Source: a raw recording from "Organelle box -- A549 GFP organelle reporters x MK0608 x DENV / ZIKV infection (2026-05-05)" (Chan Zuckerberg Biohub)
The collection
Live A549 human lung adenocarcinoma cells, each well with one GFP organelle marker and one mCherry virus reporter, are filmed with or without dengue or Zika virus, and with the replication inhibitor MK-0608 or its solvent DMSO. With this marker, the listed conditions are uninfected + DMSO, uninfected + MK-0608 (30 µM) and Zika + DMSO.
This movie: Zika virus plus DMSO; one of 16 fields of this well, not chosen for what it shows. Top left, GFP-TOMM20 (mitochondrial outer membrane), maximum projection that may not span the cells' whole depth. Top right, label-free phase, one plane. Bottom left, mCherry pAL17, a ZIKV translocation sensor; from general knowledge, not the record, such sensors are anchored in the endoplasmic reticulum and enter the nucleus once cut by the viral protease. Bottom right, merge (GFP green, mCherry magenta). Spinning-disk confocal; 0.353 µm per pixel; gamma 0.7, fixed contrast, brightest parts may saturate. Only 4 frames, at 0, 6, 12 and 18 h after the first; filming began a few hours after virus addition, dose not given. Cells may move, divide or detach unseen between frames. No bleaching, drift or focus correction.

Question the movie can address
Do sensor location, mitochondrial pattern and cell appearance change over 18 h, and if so in which cells?

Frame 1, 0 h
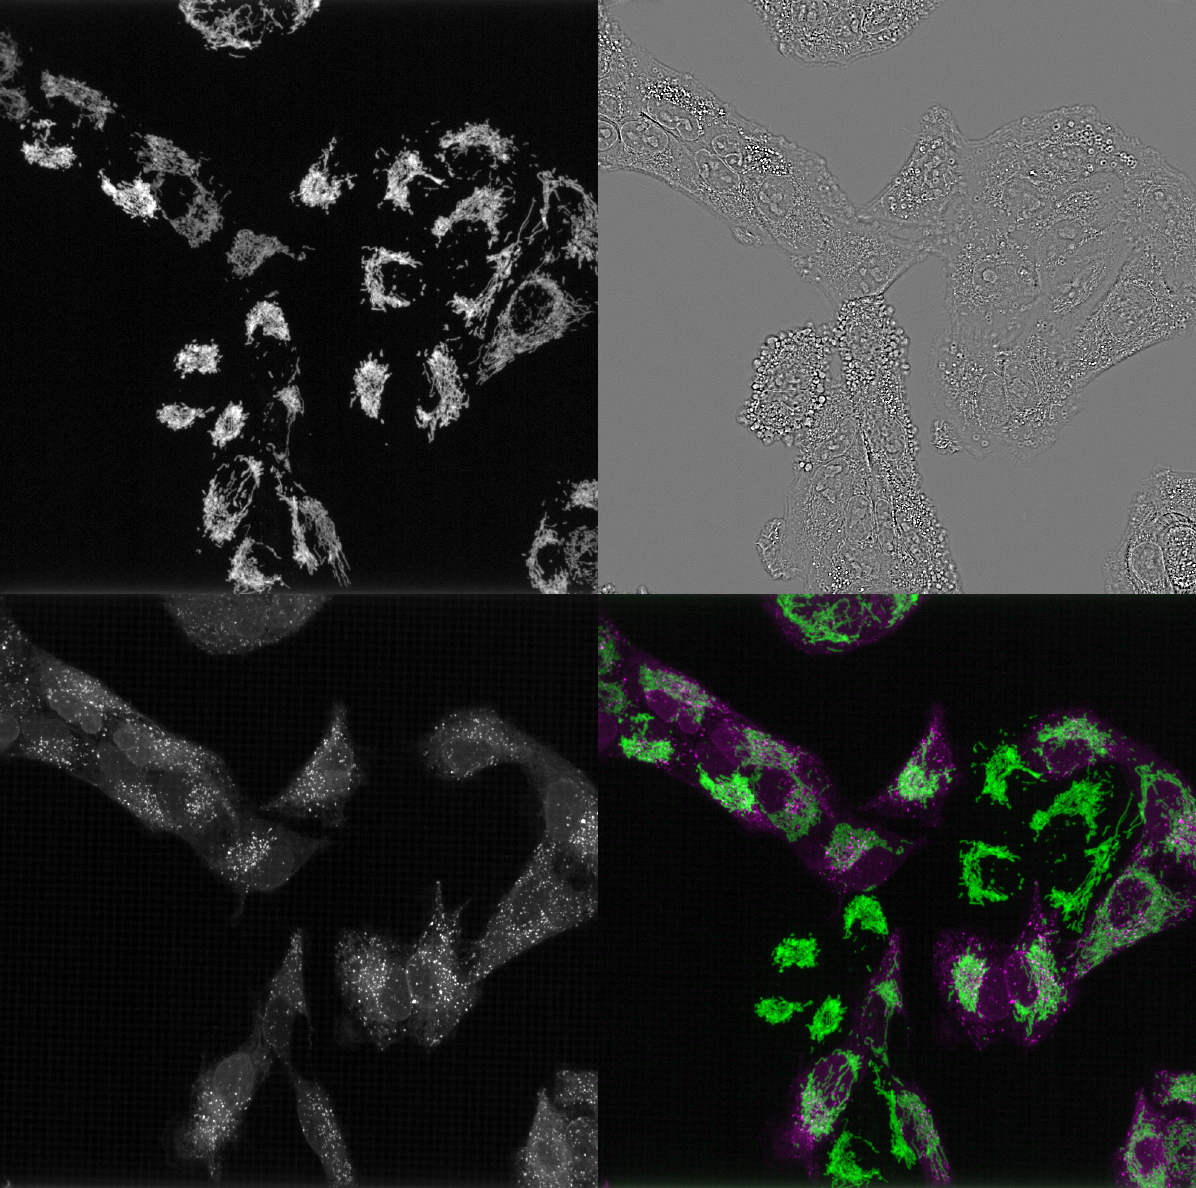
These A549 lung epithelial cells carry two reporters. TOMM20 belongs to the import complex of the mitochondrial outer membrane, so its GFP tag outlines a network that continually fuses, divides and travels along microtubules. The mCherry sensor is generally tethered to the ER, where Zika builds its replication sites; once viral NS2B-NS3 protease cuts it, the freed fragment should enter the nucleus, as a similar dengue sensor does (PMC9640912). With DMSO alone, replication is unrestrained, so the experiment asks which cells show translocation and whether their mitochondria and shape change too.

The sensor is expressed in only some cells: several in the right-hand island and the cluster below centre have bright TOMM20 but almost no mCherry, so infection in them cannot be read this way. Expressing cells show diffuse cytoplasmic signal and many puncta, perhaps sensor in lysosomes, since mCherry survives acid. Some nuclei are smooth and as bright as, or slightly brighter than, their cytoplasm. Uninfected wells contain such nuclei too, so this is probably baseline leakage.

Mitochondria range from long filaments in spread cells to dense clumps beside the nucleus. Some of the most compact lie in sensor-negative cells with blistered surfaces, including an apposed pair; sensor-positive cells in the strand and at the island's upper edge are also packed with vesicles. Compact clumps and surface vesicles occur in uninfected wells, so neither marks infection. Most cells remain flat and attached.

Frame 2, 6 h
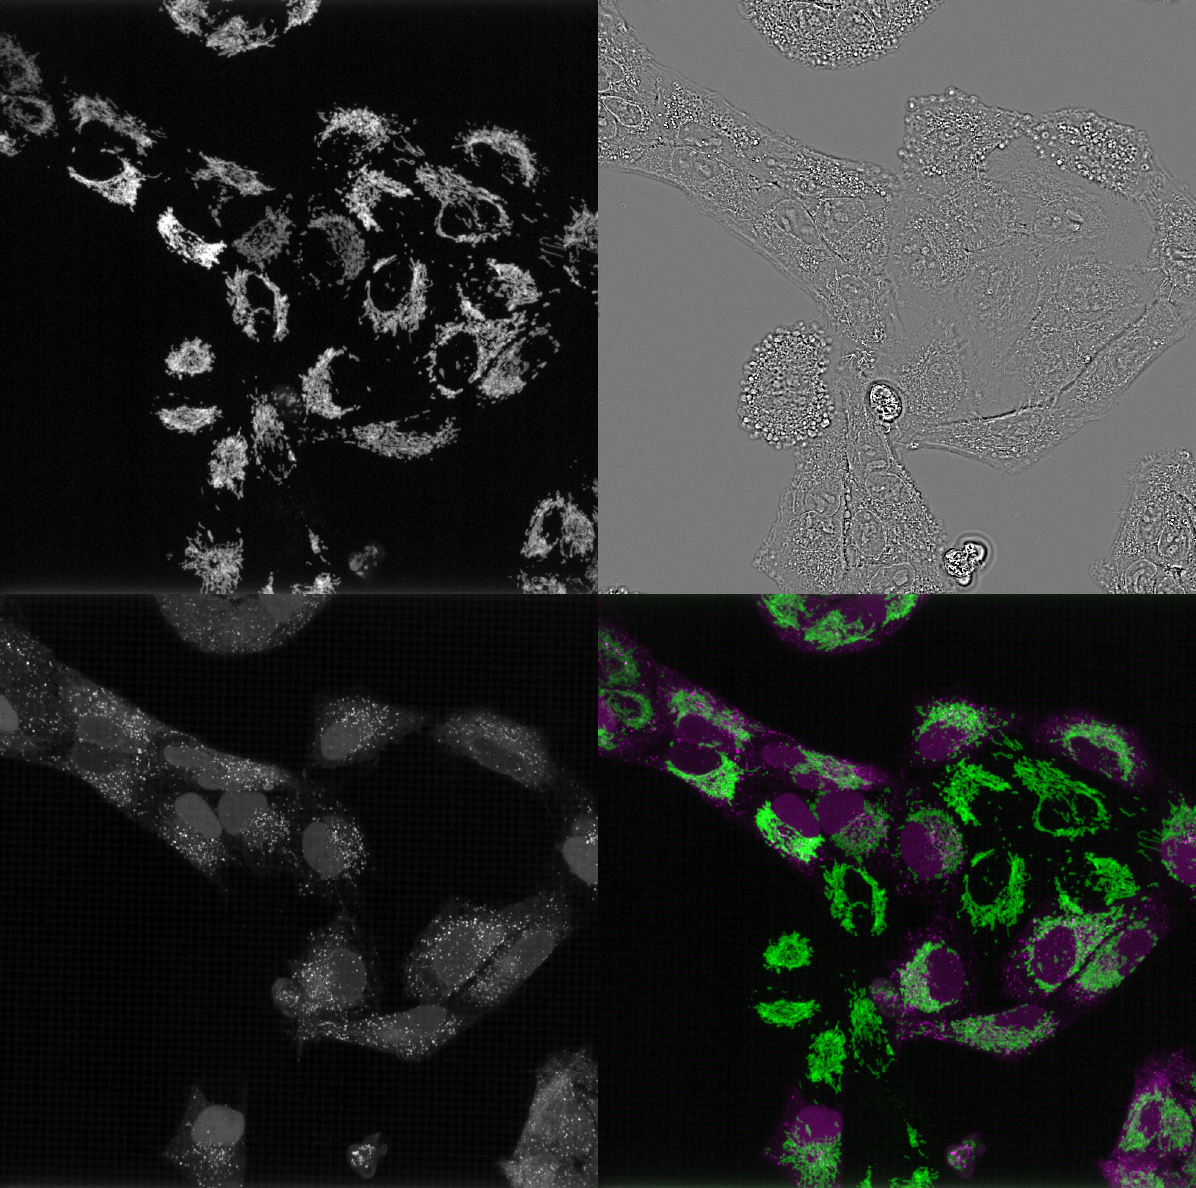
Zika protease has probably become active in a first few sensor-expressing cells. In one cell of the lower cluster and in cells at the left and right margins, smooth nuclear mCherry reaches about three times the surrounding cytoplasm or more, as expected if NS2B-NS3 is releasing the sensor fragment; uninfected wells have at most one such nucleus per field. Nuclei in the strand, at its junction with the right-hand island, and in the lower island have filled more modestly, to levels that overlap the brightest uninfected nuclei, so leakage is not excluded there. One strand nucleus stays darker than its surroundings, and the cells at the top edge and lower right remain mainly cytoplasmic.

Mitochondria have kept their perinuclear networks, often arcing around nuclei, though the right-hand cells have fewer long filaments and more short pieces. Sensor-negative neighbours look similar, so this cannot be tied to protease activity.

Two small, rounded, refractile bodies containing sensor and faint TOMM20 are probably dying cells or remnants, origin unseen.

The blistered sensor-negative pair persists attached with tight mitochondrial clumps, while their blistered neighbour's site is now flat. The two sensor-positive cells at the island's upper edge, already vesicle-filled at 0 h, now bulge with vesicles along their margins, yet their mitochondria spread in broad arcs.

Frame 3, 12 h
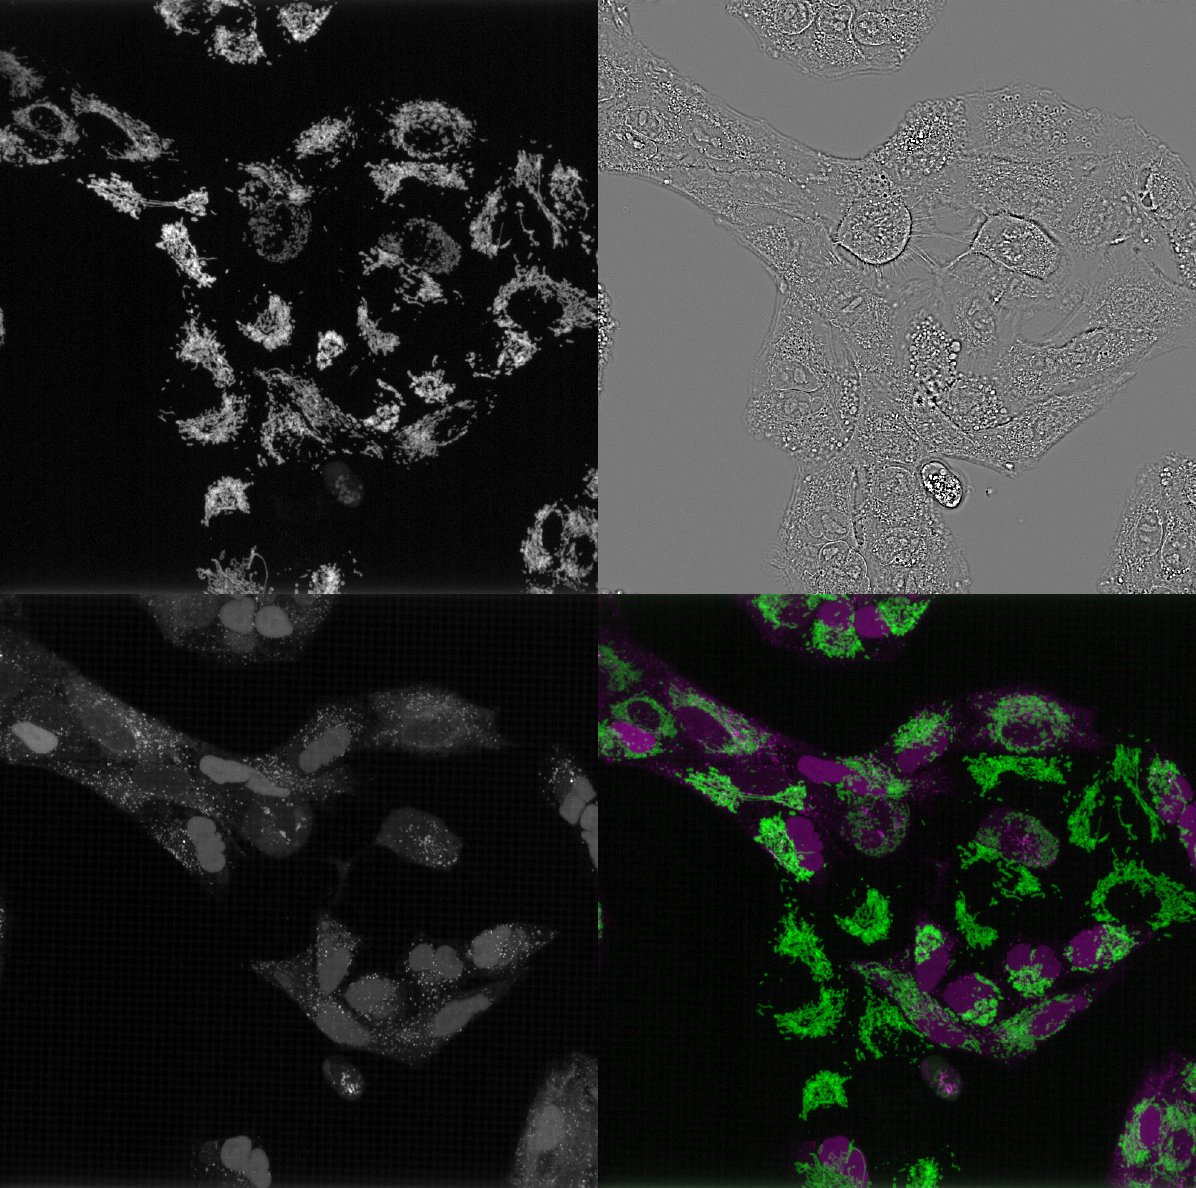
The protease signal has spread through most of the sensor-expressing cells, the largest step so far: about twelve nuclei now exceed three times their cytoplasm, against about three at 6 h and at most one in any uninfected field, so leakage alone is an unlikely explanation. The cells at the top edge, mainly cytoplasmic at 6 h, now have nuclei clearly brighter than their cytoplasm, a strand cell near the left margin has one of the brightest nuclei, and the lower-right cell shows a weaker shift. The cell at the island's upper edge remains largely cytoplasmic, so translocation is still staggered.

Several mCherry-filled nuclei look lobed or closely paired, whereas nuclei in uninfected wells stay mostly oval. In A549 cells Zika replication vesicles gather on one side of the nucleus (PMC13288479) and might indent it, but binucleation or overlap is possible here.

Two sensor-positive cells have rounded up, with retraction fibres around one and dim, short mitochondria dispersed through both. They are probably the two dim-TOMM20 cells seen with filled nuclei at 6 h; mitotic entry with nuclear envelope breakdown could explain the lost nuclear contrast, and uninfected cells round up similarly, though infection-related rounding is possible too.

Blistering looks reversible: the sensor-negative pair has flattened into two cells meeting at a clear border, with spread mitochondria. Newly vesiculated sensor-positive cells in the lower island hold tight mitochondrial clumps, so blistering crosses sensor status and often, though not always, accompanies compaction.

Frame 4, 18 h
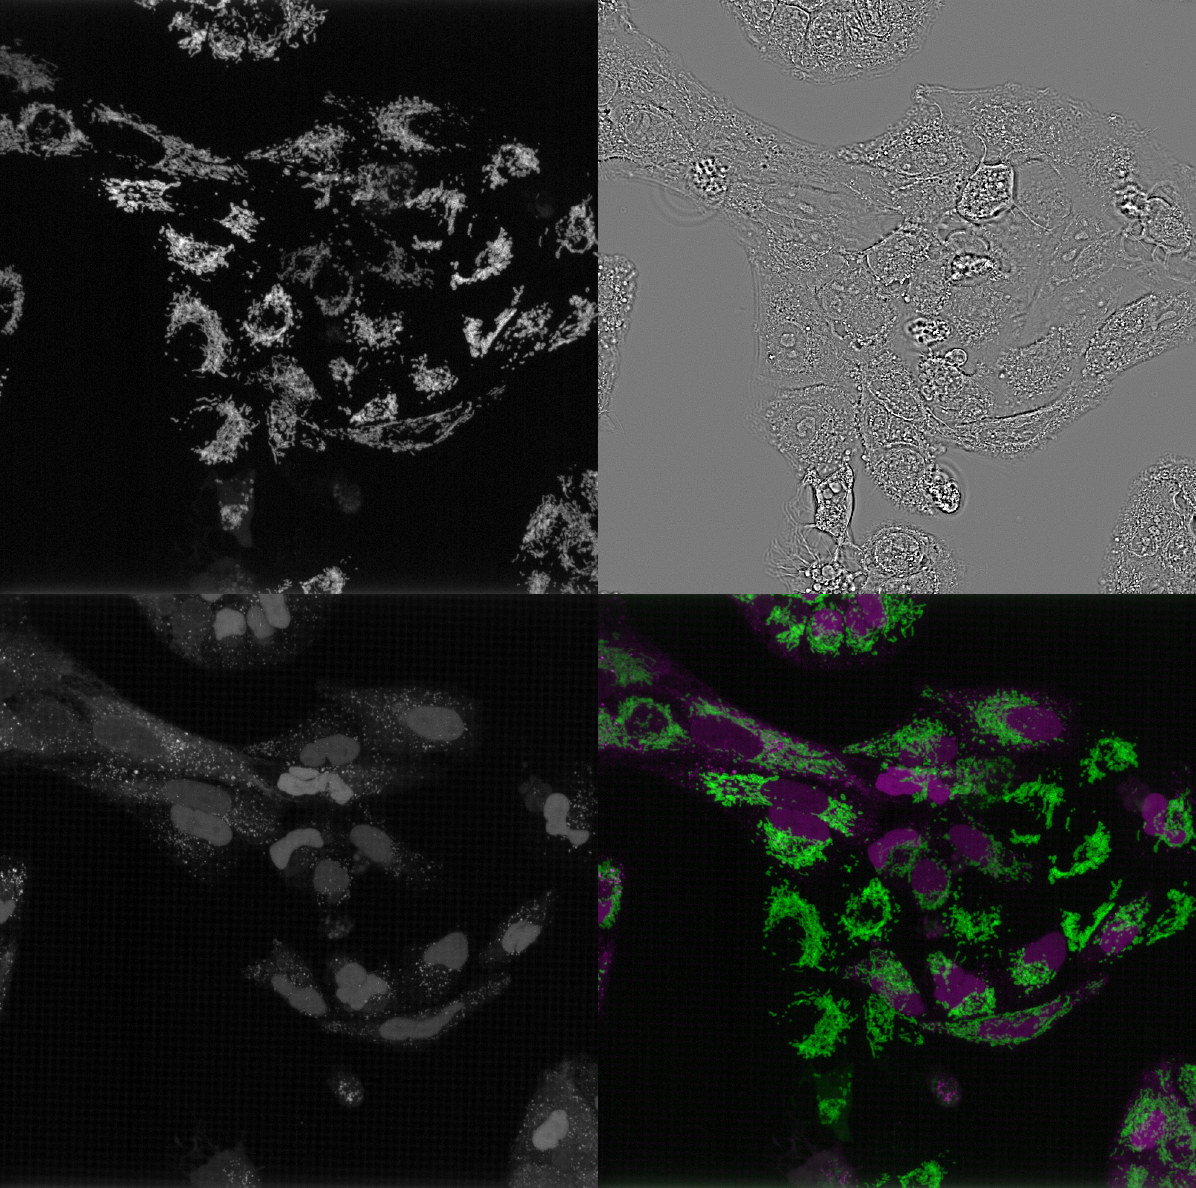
Protease activity now seems to have reached most sensor-expressing cells, while some cells in the population are dying. The island's upper-edge cell, cytoplasmic until now, has a sensor-filled nucleus, and nuclear signal in the lower-right cell has strengthened. One strand nucleus is still darker than its cytoplasm, so translocation remains incomplete. The very bright strand nucleus of 12 h is no longer in view, its fate unseen.

The two rounded cells are gone. Near their sites, flat dim-TOMM20 cells have at least three sensor-filled nuclei, which favours mitotic exit and respreading, though division was unseen. Another cell in the upper island, at a site that held a flat sensor-negative cell at 12 h, has newly retracted, with dim, scattered mitochondria; it could be entering mitosis or dying.

Below the cluster, a sensor-negative cell has shrunk, its mitochondria reduced to a small clump in diffuse haze. The sensor-positive cell beneath it has retracted and blebbed, losing its bright nuclei and mitochondrial network, probably through membrane rupture. A sensor-positive cell at the island's right edge has also shrunk, with clustered bright nuclei beside refractile remnants. Another remnant lies next to the lower-island vesiculated cell, whose tight mitochondrial clump appears to persist, so it does not show that blistering led to death.

Surviving cells keep perinuclear mitochondria, with more short pieces and clumps in sensor-negative cells too, whereas long-filament networks remain common in uninfected wells. Neither mitochondrial change nor death follows translocation alone, and infection as the cause remains unproven.

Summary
TOMM20 marks the mitochondrial outer membrane. The sensor, from general knowledge, stays on the ER until Zika NS2B-NS3 protease frees a fragment that enters the nucleus; a similar dengue sensor began translocating about 8 h after infection (PMC9640912). DMSO leaves replication unrestrained.

At 0 h, sensor-expressing A549 cells held diffuse cytoplasmic signal and many puncta, with little nuclear contrast. By 6 h, a few nuclei were strongly filled and others in the strand and island modestly so. The main rise came by 12 h: nuclei above three times their cytoplasm went from about 3 to 12, including the top-edge cells; many looked lobed or paired, and two sensor-positive cells had rounded up. By 18 h there were about 15, including the late upper-edge cell, but at least one strand nucleus stayed dark. This staggered onset could reflect differing infection times or replication rates.

Mitochondria mostly kept perinuclear networks, with fewer long filaments and more short pieces or clumps in both sensor-positive and sensor-negative cells. Refractile remnants appeared from 6 h; by 18 h, one sensor-positive cell had probably ruptured, another had shrunk at the right edge, and a sensor-negative cell had shrunk.

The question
The movie answers this partly. Sensor location clearly changes, mostly between 6 and 12 h. Three uninfected fields (two with DMSO, one with MK-0608) had at most one strongly filled nucleus at any time, and a second Zika field of this well rose from none at 6 h to about 13 at 12 h. Baseline leakage therefore explains only weak nuclear signal, and viral protease is the likely cause. The MK-0608 wells are uninfected, so they do not test whether blocking replication prevents translocation.

Mitochondria change modestly, and not only where the sensor moves. Uninfected fields keep many long-filament cells at 18 h but also contain compact clumps, and no reliable measure of fragmentation separated the two. Blistering crosses sensor status and also occurs without virus: a sensor-negative pair is blistered at 0 and 6 h and flat at 12 h, while other sensor-positive cells are vesiculated at 0 and 6 h or become so by 12 h. Death at 18 h includes cells of both kinds. Sensor-negative cells may still be infected, and six-hour gaps prevent secure tracking, so the movie cannot link infection to mitochondrial change or death in individual cells.

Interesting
1. Sensor-filled nuclei go from mostly oval at 6 h to lobed, kidney-shaped or clustered at 12 and 18 h. A second Zika field shows the same, and uninfected nuclei stay mostly oval. Zika replication vesicles gather beside the nucleus in A549 cells (PMC13288479) and may indent it; binucleation or overlap could look the same. Confidence is moderate for the shapes, low for the cause. A lamin and DNA stain with NS3 or dsRNA labelling, compared with uninfected cells, would test this.

2. Sensor puncta fade as nuclei fill, though some persist in the strand. The bright puncta's share of sensor-covered area falls from about 5.3% to 1.2%, a drop near 78%, against 21 to 42% in three uninfected fields, so bleaching or focus alone is unlikely to explain it. Cleavage may reduce sensor delivery to lysosomes, or lysosomes may change. Confidence is moderate for the loss, low for the cause. A protease-resistant sensor and a lysosomal dye would separate these.

3. The two cells rounded at 12 h have dispersed short mitochondria and no filled nucleus, and flat cells with filled nuclei lie near their sites at 18 h. Cells with active protease may still divide. Confidence is low, because division was unseen. Imaging every ten minutes with a chromatin marker would show it.

